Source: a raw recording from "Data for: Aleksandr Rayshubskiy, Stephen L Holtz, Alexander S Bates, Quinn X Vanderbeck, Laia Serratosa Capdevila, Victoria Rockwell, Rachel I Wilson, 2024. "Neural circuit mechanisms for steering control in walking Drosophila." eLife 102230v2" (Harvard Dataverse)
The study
The authors study how neural circuits control steering in walking Drosophila. This part of the deposit holds 177 two-photon trials of the central complex from four experimental and four control flies. The inferred purpose is to puff a substance (presumably ATP) to activate P-EN1 neurons through the ATP-gated channel P2X2 while imaging E-PG compass neurons.

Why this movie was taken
It is one control trial, inferred to carry GCaMP6f in E-PG neurons (60D05) and P2X2 without a P-EN1 driver. The living fly is inferred to be tethered on a ball; walking is not shown. Top: green is inferred GCaMP6f, magenta the red detector (source unknown). Bottom: green dF/F of the same field, black-red-yellow-white for 0 to 3.0, relative to each pixel's 20th percentile. 250 frames, 0.242 s apart, cover 60.5 s. Inferred puffs at 2.4, 11.0, 17.1, 23.5, 29.0, 34.9, 40.6, 47.4, 53.1 and 57.8 s; dose and site not recorded. Each frame averages 3 volumes of 16 planes, so depths overlap. Smoothed, no motion correction: brain movement can change dF/F, and dim areas show noise. Neuropil not named (possibly the ellipsoid body seen obliquely); orientation and scale unknown. The recording was not chosen for what it shows and may be uneventful.

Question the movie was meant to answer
Does the level or position of the green signal change over the trial, and does any change relate to the puff times in a fly without the P-EN1 driver?

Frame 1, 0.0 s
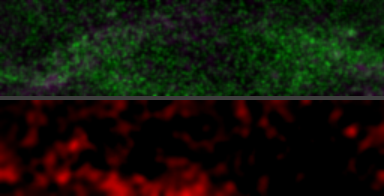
E-PG neurons, the fly's compass cells, probably supply most of the GCaMP6f signal here. Each one has dendrites in a wedge of the ellipsoid body and sends its axon to the protocerebral bridge and gall. Other work shows that recurrent excitation and broad inhibition confine their activity to a single bump around the ellipsoid body, which tracks heading. P-EN1 neurons, which carry turning signals, push that bump round as the fly rotates. If ATP is puffed onto P2X2-expressing P-EN1 cells, cations should enter and drive them, displacing the bump. This fly lacks the P-EN1 driver, so it tests what the puff does without that step: leaky channel expression, pressure moving the brain, native responses to ATP or its breakdown products, or the compass's own drift.

No puff has come yet, so this is spontaneous activity. GCaMP6f marks an oblique band on one side and a broader patch on the other, with dimmer tissue between, but raw brightness mixes calcium with the amount of labelled neurite. Relative to baseline, the broad patch is mostly quiet, while modest elevation runs along the lower edge between the two and into the band's side. That could be a weak bump, but it is patchy and reaches dim tissue, so noise or brain movement could also explain it.

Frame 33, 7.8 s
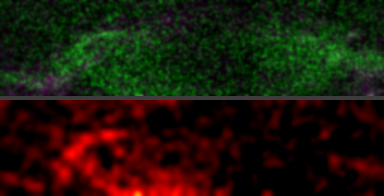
The E-PG neurons on the band's side probably hold a sustained, localised rise in activity that the first puff neither starts nor moves. Along the lower edge next to the band, relative fluorescence roughly doubles before the puff, from about 0.4 at the start to 0.9 at 1.7 s, and it is already easing when the puff comes at 2.4 s. It then swings between about 0.4 and 0.75 in the same place, with a dip at 5.8 to 6.3 s that the band shares and a partial recovery by 7.8 s, while the broad patch opposite stays at its baseline. GCaMP6f signals decay within about a second or less in other work, so a rise this lasting would need continued firing, as recurrent excitation would provide in a bump held at a steady heading. The shared swings suggest that the drive to the whole group varies while its position does not.

This persistence weakens the earlier suggestion of noise alone. Brain movement remains a partial explanation, because the strongest rises follow the band's outline and the field edge, but the red detector shows only small shifts. Without the P-EN1 driver, no displacement was expected, and none is clear.

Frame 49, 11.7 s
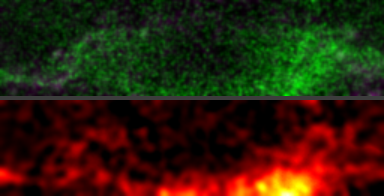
The E-PG population is probably beginning to shift its peak activity from the band's side to the broad patch, within about 0.7 s of the second puff (11.0 s). From 7.8 to 11.2 s activity stayed along the band and adjoining lower edge, strongest near 8.3 s, with the patch near baseline. The patch's lower margin lifts slightly at 11.4 s, and by 11.7 s it reaches a relative fluorescence near 2. The lower edge has not yet given way: it still averages about 0.75, the strip joining it to the patch is raised as well, and the band is only a little dimmer. Gain therefore comes before loss, with both groups briefly active together. A bump sliding round the ring past the field edge would give this overlap, and so would a new bump igniting before broad inhibition silences the old one.

GCaMP6f also brightens through the patch's interior, with no matching rise in the red detector and almost no shift of the tissue, so brain movement alone is unlikely. Without the P-EN1 driver, the fly may have turned, spontaneously or startled by the puff; leaky P2X2 or native ATP responses remain possible. The first puff produced no such shift, so one coincidence cannot establish cause.

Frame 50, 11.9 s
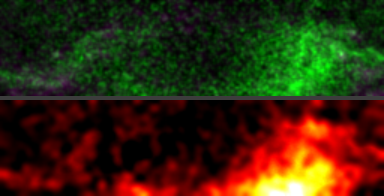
The E-PG neurons of the broad patch are still being recruited, so the shift reported at 11.7 s is continuing. Within one frame (0.24 s), GCaMP6f rises from the patch's lower part up through most of its interior; the lower half climbs from an average relative fluorescence of about 1.2 to 1.9, and the lower margin reaches nearly 3, the top of the scale. The older group has not been silenced yet: the lower edge weakens only in its middle and still averages about 0.7. The circuit therefore holds two active sites for about half a second, with the new one winning. In a network with mutual excitation and broad inhibition, such a state should be unstable.

The upward spread could mean that neighbouring wedges are joining, or that the same cells' neurites, overlapping in depth, are filling with calcium. The peak meets the field edge, so its true centre may lie outside view.

A small spot beside the patch visible in both detectors barely moves, which further weakens brain movement as the cause. The rise is still building about 0.9 s after the puff, but a turn by the fly would explain it equally well.

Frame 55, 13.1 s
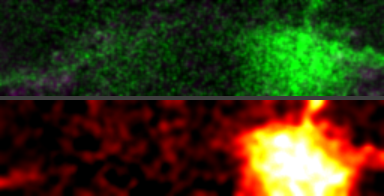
The active E-PG neurons are probably now firing strongly and steadily, and they have silenced the group they replaced. The lower edge, still about 0.7 at 11.9 s, drops to 0.2 by 12.1 s and to baseline by 12.6 s, roughly half a second after the patch began to rise. That order, gain first and loss after, is what competition through broad inhibition would produce. GCaMP6f in the patch keeps rising for about 2 s after the puff, longer than one brief calcium pulse would last, until its core is at the top of the scale by 13.1 s.

From 12.1 s a thin neurite running up from the patch brightens, and another leaving its outer side climbs with it. Calcium is therefore elevated in processes connected to the patch, probably axons carrying spikes; E-PG axons leave the ellipsoid body for the bridge and the gall (PMC5440168). That favours coordinated activity of a few cells over brain movement, although their identity is unconfirmed.

By 13.1 s the upper interior has nearly caught up with the lower margin, so much of the peak is now in view. This may be more wedges joining or a small drift. A turn by the fly could still explain it without any puff effect.

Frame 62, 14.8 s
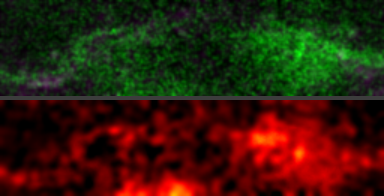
The E-PG neurons of the broad patch have probably stopped firing strongly and are giving way to another group, nearly 4 s after the second puff. Before stopping, the activity shifts within the patch: from 13.6 to 14.1 s the lower margin falls from about 2.4 to 1.7 while the upper, inner part stays high, as if the bump were edging along the ring. GCaMP6f then weakens everywhere from 14.3 s and drops to about 0.5 in the lower half and 0.9 in the upper by 14.8 s, with the neurites fading too. The lower half loses about three quarters of its signal in half a second, close to the sensor's own decay, so the cells' drive probably dropped abruptly.

As the patch collapses, the lower edge next to the band rises, from 0.1 at 14.3 s to 0.3 at 14.6 s and 0.85 at 14.8 s. It lifts along its length together, with no wave arriving from the patch, so the bump seems to jump, or to move faster than the frames resolve. Broad inhibition would silence the cells left behind. The red detector barely shifts during the exchange, so sideways movement is an unlikely cause.

No puff falls near this switch, so the compass can probably shift without one. That weakens the case that the 11.0 s puff caused the first shift, although a delayed recovery from it is not excluded.

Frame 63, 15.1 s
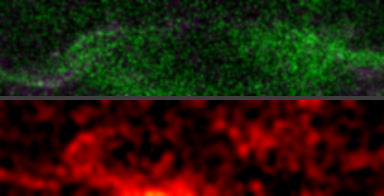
The E-PG population has probably completed its handover, and the compass is returning to roughly the position it held before the second puff. Within one frame (0.24 s) the broad patch loses most of its remaining GCaMP6f signal, from a relative fluorescence of about 0.9 to 0.4 in its upper half and to 0.2 in its lower half. Meanwhile the rise along the lower edge holds at about 0.8, the level and extent it had before the puff, and the band's lower part lifts with it. A further frame of this exchange strengthens the case for a relocating bump, with newly driven cells recruiting neighbours while broad inhibition helps silence the old group. The patch's residual fade may be mostly calcium clearance and sensor decay.

The peak meets the field edge, so its centre may be hidden. The tissue hardly shifts in this frame, so movement can add little to the rise there, although a depth change is not excluded.

The next puff is 2 s away, so none triggered this step directly. A return to the earlier site fits the fly turning back, but also recovery from a transient displacement at 11.0 s.

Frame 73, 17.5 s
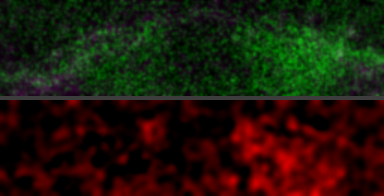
The E-PG neurons of the broad patch are probably becoming active again as the group along the lower edge shuts down, a second shift in the same direction as the one at 11.7 s. GCaMP6f along the lower edge holds near 0.7 until about 16.3 s, with the patch near its floor. By 16.5 s that edge has dropped to 0.4 and the patch has begun to rise, and by 17.5 s the patch averages a relative fluorescence of about 0.4, spread unevenly through its interior, while the edge is down to about 0.2.

The exchange begins about half a second before the third puff (17.1 s), so that puff cannot have started it, although it could add to the later rise. This supports spontaneous compass movement, such as the fly turning, and further weakens the 11.0 s puff as a necessary trigger.

The activity is still much weaker and patchier than at 13.1 s, so a compact bump is not yet established. The tissue shifts only slightly here, too little on its own to explain gain in one place with loss in another.

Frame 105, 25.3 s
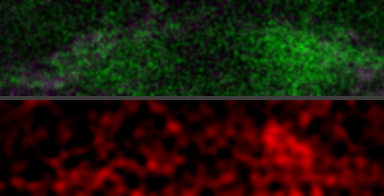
The broad patch's E-PG neurons probably fired two compact bouts, with a weak, brief return of activity to the other side between them. The first bout peaks at 18.7 s at about 0.9 across the patch's lower half (1.5 at its margin), so the shift begun before the third puff did become a compact peak. As it falls, the lower edge next to the band rises from 0.1 to 0.4 at 19.4 s and the band lifts slightly, then both subside by 20.2 s. This resembles the exchange at 14.8 s on a smaller scale, as if a weakened bump briefly re-formed at its earlier site, and the tissue hardly shifts meanwhile.

From 20.4 s modest activity is back in the patch, mostly near its upper inner border, and it lingers through the fourth puff (23.5 s). The lower half then fires a short bout, from about 0.3 at 23.8 s to 0.9 at 24.3 s, and is down to 0.2 by 25.0 s; at 25.3 s what remains lies higher in the patch. The edge rises again at 24.8 to 25.0 s, but the tissue shifts then, so that exchange is doubtful.

The second bout peaks 0.8 s after the puff, so a contribution is possible. It is no larger than the 18.7 s bout, which built before its puff, and far smaller than the surge from 11.7 s.

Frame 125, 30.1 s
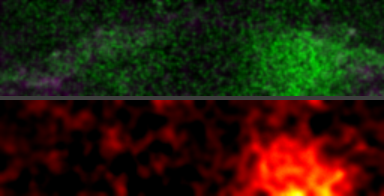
The E-PG neurons of the broad patch probably flicker through weak activity, then fire together strongly about a second after the fifth puff (29.0 s). GCaMP6f rises through the patch from 25.5 s, peaks near 25.8 s at about 0.8 across the lower half, fades by 26.5 s, returns weakly nearer the inner border at 27.7 s and is low at 29.4 s. It climbs from 29.6 s, and by 30.1 s relative fluorescence across the lower half averages about 1.1, reaching 1.5 to 2 at its brightest.

The band and lower edge are already near baseline, so this is not the exchange seen at 11.7 s. A weak bump may be strengthening, or one may be re-entering from beyond the field edge, where the signal peaks. The tissue shifts slightly at 29.2 to 29.4 s but is back in place by 29.9 s while the rise continues, making sideways brain movement an unlikely cause, though a depth shift remains possible.

Three rises now peak within about 2 s of a puff (11.0, 23.5 and 29.0 s), reopening a puff contribution, perhaps startle-evoked walking or turning. But the 25.8 s peak came 2.3 s after a puff, and the first puff had no such rise, so chance remains plausible.

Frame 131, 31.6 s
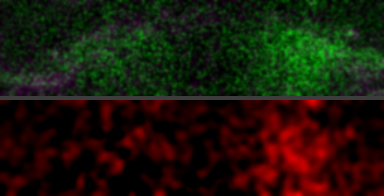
The broad patch's E-PG neurons have probably fired only a short burst, which tapers off in place. GCaMP6f holds an average relative fluorescence of about 1.1 in the patch's lower half, 1.5 to 1.7 at its brightest, until 30.6 s, then falls to about 0.4 by 31.6 s. That decline takes about a second, slower than the abrupt loss at 14.8 s, so firing probably wound down gradually while calcium cleared. The upper half peaks at 30.6 s, when the lower margin is already declining, a small version of the upward shift seen before the 14.8 s collapse.

No other group gains as the patch fades: the band and the edge between them show only patchy flicker. The bump therefore seems to have weakened rather than been handed over, unless it left the imaged field. The patch's outline holds its general position, making sideways brain movement an unlikely cause, although a depth shift is not excluded.

The burst is over about 2.5 s after the puff at 29.0 s, whereas the activity following the 11.0 s puff lasted longer and ended in an exchange. A brief puff-evoked drive would fit this burst, but the differing responses argue against a stereotyped effect, and a spontaneous burst fits equally well.

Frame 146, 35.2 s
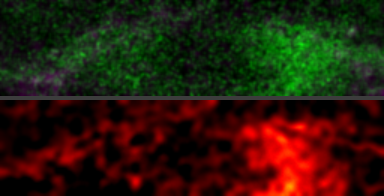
The E-PG neurons of the broad patch probably kept up weak, uneven firing and are now being driven harder together. GCaMP6f recovers slightly by 31.8 s and holds near 0.4 to 0.5 until 33.3 s, then sags to about 0.3 at 33.8 to 34.0 s, but the patch never goes fully quiet. So the tapering reported at 31.6 s was a lull in a persistent weak bump, not the end of activity. A position held through these swings fits recurrent excitation maintaining the bump while its overall drive varies.

The lower half doubles to about 0.6 by 34.3 s, before the sixth puff (34.9 s), and stays there. By 35.2 s the whole patch averages about 0.75, with 1 to 1.5 at its core. The puff therefore did not start this rise, though it could have boosted the last step, as could walking or turning. The lower edge stays weak, so no handover is evident. The tissue shifts briefly at 35.0 to 35.2 s, which brightens the band's outline and may exaggerate the step in the patch's upper half, but it cannot explain the rise already under way at 34.3 s.

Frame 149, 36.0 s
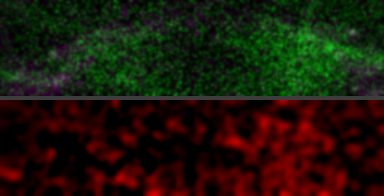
The broad patch's E-PG neurons probably lost their shared drive about a second after the sixth puff (34.9 s), ending a short bout. GCaMP6f holds at a relative fluorescence of about 1 to 1.5 at 35.5 s, strongest low in the patch. By 35.7 s the upper part is weakening while the lower half persists, and by 36.0 s the whole patch has dropped to patchy levels near 0.5. Most of that loss comes in one frame, near the limit of the sensor's own decay, so firing probably stopped rather than tapering as at 31.6 s.

Only scattered flicker appears along the lower edge, so no handover is established; the bump may have weakened or left the field. The spot near the patch stays put, but the band's outline flattens at 36.0 s, so tissue movement may exaggerate the drop.

After the 11.0 s puff, activity built for about 2 s; here it falls within 1.1 s, further evidence against a stereotyped puff response.

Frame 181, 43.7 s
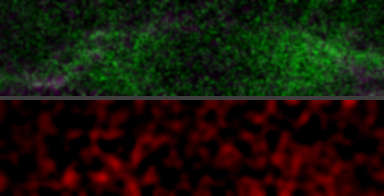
The broad patch's E-PG neurons probably fire in two weak bouts of its lower half, with activity shifting higher in the patch between them. GCaMP6f builds again from 36.7 s to an average of about 0.7 in the lower half at 37.4 to 37.9 s, so the drop at 36.0 s was a dip rather than the end of that bout. The lower half is near baseline by 38.4 s, but the upper inner border rises to about 0.5 at 39.2 to 39.4 s before fading by 40.4 s. Small tissue shifts occur around then, so this change of place is only tentatively a drifting bump.

After the seventh puff (40.6 s), the patch's lower margin begins to recover by 41.1 s and holds a compact bout from 41.3 to 42.5 s, near 0.6 across the lower half and brightest, at about 1.3, near 41.8 s. The lower edge next to it also rises, to about 0.4 at 42.0 s, while the patch is still active. The bout may have widened or begun to slide along the field edge, but both sites fade by 43.5 s without a handover.

The 37.4 to 37.9 s peak, about 2.5 to 3 s after a puff, shows that similar activity arises without close puff timing. A puff contribution to the later bout thus remains possible but unnecessary; brain movement across the field edge could also shape it.

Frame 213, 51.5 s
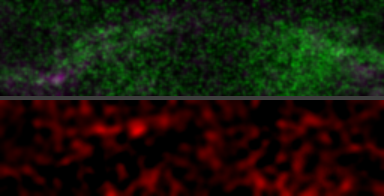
The E-PG neurons in view probably spent most of this interval at low, poorly coordinated activity, with two weak exceptions in the broad patch. GCaMP6f stays patchy on both sides from 43.7 to 46.4 s, apart from a single slight lift at 44.9 s. The patch's lower margin then rises from 46.7 s to about 0.65 at 47.1 to 47.4 s, so this small bout is already at its height when the eighth puff comes (47.4 s), and it sags by 47.6 s. A second one, near 0.5, runs from 48.6 to 49.1 s and has gone by 49.3 s. Both hug the field edge, so they could be the fringe of a bump centred outside view, brief weak bursts, or tissue moving across that edge.

No clear handover follows. The small rise on the band's upper part at 51.5 s appears as the red-detector spot at the band's outer end sharpens, so movement is a likely contributor.

The eighth puff thus evokes nothing like the 11.7 s surge, and the bout nearest it began about 0.7 s too early. Low drive, as in a fly standing still, would fit, but walking was not recorded here.

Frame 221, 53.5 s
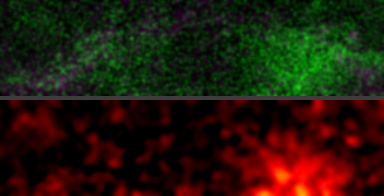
The E-PG neurons of the broad patch are probably leaving their quiet period and rebuilding a local group of active cells. GCaMP6f steps up at the patch's lower margin at 52.2 s, reaches a relative fluorescence of about 1 at its brightest by 52.5 s, and sags slightly at 52.7 s. It holds near 0.6 across the lower half, then strengthens to about 0.85 there at 53.5 s, 1.5 at the margin, spreading upward. The same place is re-engaged as in earlier bouts, as expected if recurrent excitation amplifies a weak bump once overall drive rises.

The rise starts about 0.9 s before the ninth puff (53.1 s) and nearly 5 s after the eighth, so neither is needed to explain its onset. The step at 53.5 s follows the ninth by 0.4 s and could include a boost from it, but the 35.2 s bout also built before its puff.

The band stays near baseline, so no handover is evident. The peak again meets the field edge, so a bump entering from outside, or tissue movement there, remains possible.

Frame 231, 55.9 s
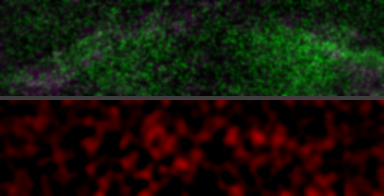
The broad patch's E-PG neurons probably reached a brief peak of shared firing, then wound down without passing activity to another group. GCaMP6f peaks at 53.7 s, averaging about 1 across the lower half and nearly 2 at the margin. By 54.2 s the margin is almost as bright, but the signal higher in the patch has halved, so the active zone has narrowed toward the field edge. The lower half then falls steadily, to about 0.6 at 54.7 s and 0.2 by 55.2 s. That decline takes well over a second, longer than the sensor's own decay, so the drive probably tapered, as in the burst that ended by 31.6 s, rather than stopping at once.

The faint rise on the band side at 55.2 s is little above flicker, and the lower edge's small lift at 53.9 s lasts one frame, so no handover is established. The narrowing could mean a bump leaving the field, and small tissue shifts leave room for movement.

The peak comes 0.6 s after the ninth puff (53.1 s), sooner than the burst after 29.0 s peaked. A puff-related boost remains possible, but this bout began before its puff.

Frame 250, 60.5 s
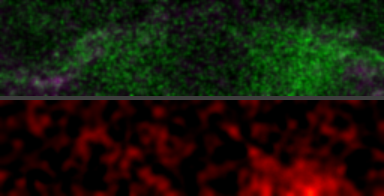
The broad patch's E-PG neurons probably fire in three weak bouts, separated by lulls, without handing activity elsewhere. GCaMP6f at the patch's lower margin lifts to about 0.4 to 0.5 at 56.4 to 56.9 s, with no puff for 3 s before. It rises again at 57.8 s, within the frame that spans the tenth puff (57.8 s), reaches about 1 at its brightest at 58.1 s, is patchy by 58.6 s, and returns at 60.3 to 60.5 s, some 2.6 s after the puff. The band stays near baseline.

The middle bout coincides with the puff almost too closely to be a response to it, and the others show the same place re-engaged without close puff timing. A weak bump with fluctuating drive would fit all three, as would a bump or tissue crossing the field edge.

Across the trial, activity changes in level and position. The patch's lower half does tend to stand higher in the second or so after a puff than just before it, yet latency, size and duration vary, several rises precede their puffs and others come between them. That favours spontaneous compass dynamics over a stereotyped puff effect, though occasional startle or native ATP responses are not excluded.

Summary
E-PG neurons, probably the main GCaMP6f source here, are thought to hold heading as one bump of activity, kept compact by mutual excitation and broad inhibition. At the start, activity lay along the band and adjoining lower edge, and it persisted through the first puff. From 11.4 s the broad patch rose while the edge was still active; by 12.1 s the edge had collapsed, and by 13.1 s the patch's core reached the top of the scale. At 14.6 to 15.1 s the patch collapsed as the lower edge returned to its earlier level. From 16.5 s activity moved back to the patch, peaking more weakly at 18.7 s, with a brief, weak return to the edge at 19.4 s.

Afterwards the same patch fired in repeated bouts, the strongest near 30.4 and 53.7 s, with weaker ones near 24.3, 25.8, 35.5, 37.7, 41.8, 47.2, 58.1 and 60.5 s. Even in lulls its GCaMP6f signal stayed roughly a fifth or more above its level in the first 11 s, while the lower edge stayed over a third below its own. Early on the bump probably moved; later it mostly stayed on the patch's side with fluctuating strength, or lay partly out of view.

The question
The movie answers this partly. Level and position clearly change: compare 0.0 s with 13.1 s, and 14.3 with 15.1 s for the return. No stereotyped response to the puffs is seen. The first puff moves nothing, and the return at 14.6 s has no puff near it. Rises near the third, sixth, eighth and ninth puffs begin beforehand (16.5, 34.3, 46.7, 52.2 s), the one at the tenth starts with it, and those at 25.8, 37.7 and 60.5 s come over 2 s after a puff. There is still a weak average tendency: over the third to ninth puffs, the patch's lower half stands near 0.35 just before a puff and 0.6 about 0.6 to 1.6 s after, somewhat more than chance alignment of the same trace would usually give. Because bouts and puffs both recur every several seconds, that may be coincidence. Another trial of this fly shows no such tendency over ten puffs, and its largest shift begins about a second before a puff; a control fly with no puff logged also changes sides. A fly with the P-EN1 driver, compared in the same way, shows a rise on one side of its neuropil after all five puffs. An occasional puff contribution, perhaps through startle, cannot be excluded, because walking is not shown and the field cuts off peaks.

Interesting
1. Thin neurites joined to the patch brighten with it, and the upper one is dimmer in the 30.4 s burst roughly in proportion to the patch. They may be axons of the active cells, leaving for the bridge and gall (PMC5440168), so one imaging field may show a bump's dendrites and output together. Confidence is moderate that they are connected processes, low on their targets. Sparse labelling, with imaging of the patch and bridge together, would test this.

2. Early activity changes sides, whereas later bouts mostly rise and fall in the patch. The fly may have turned early, then kept roughly one heading while its arousal or turning varied; bump strength varies with turning speed in other work (PMC5440168). Confidence is low, because a bump outside the field would look similar. Imaging the whole ellipsoid body with ball tracking would separate these.

3. At the first shift the new site was active for about half a second before the old one fell silent, whereas on the return the two changed almost together. The first may be a new bump igniting and then winning through broad inhibition, or a bump sliding along the ring just outside view. Confidence is low, since the field edge hides the route between them. Faster imaging of the whole ring, or silencing the neurons that spread inhibition among compass cells, would test this.

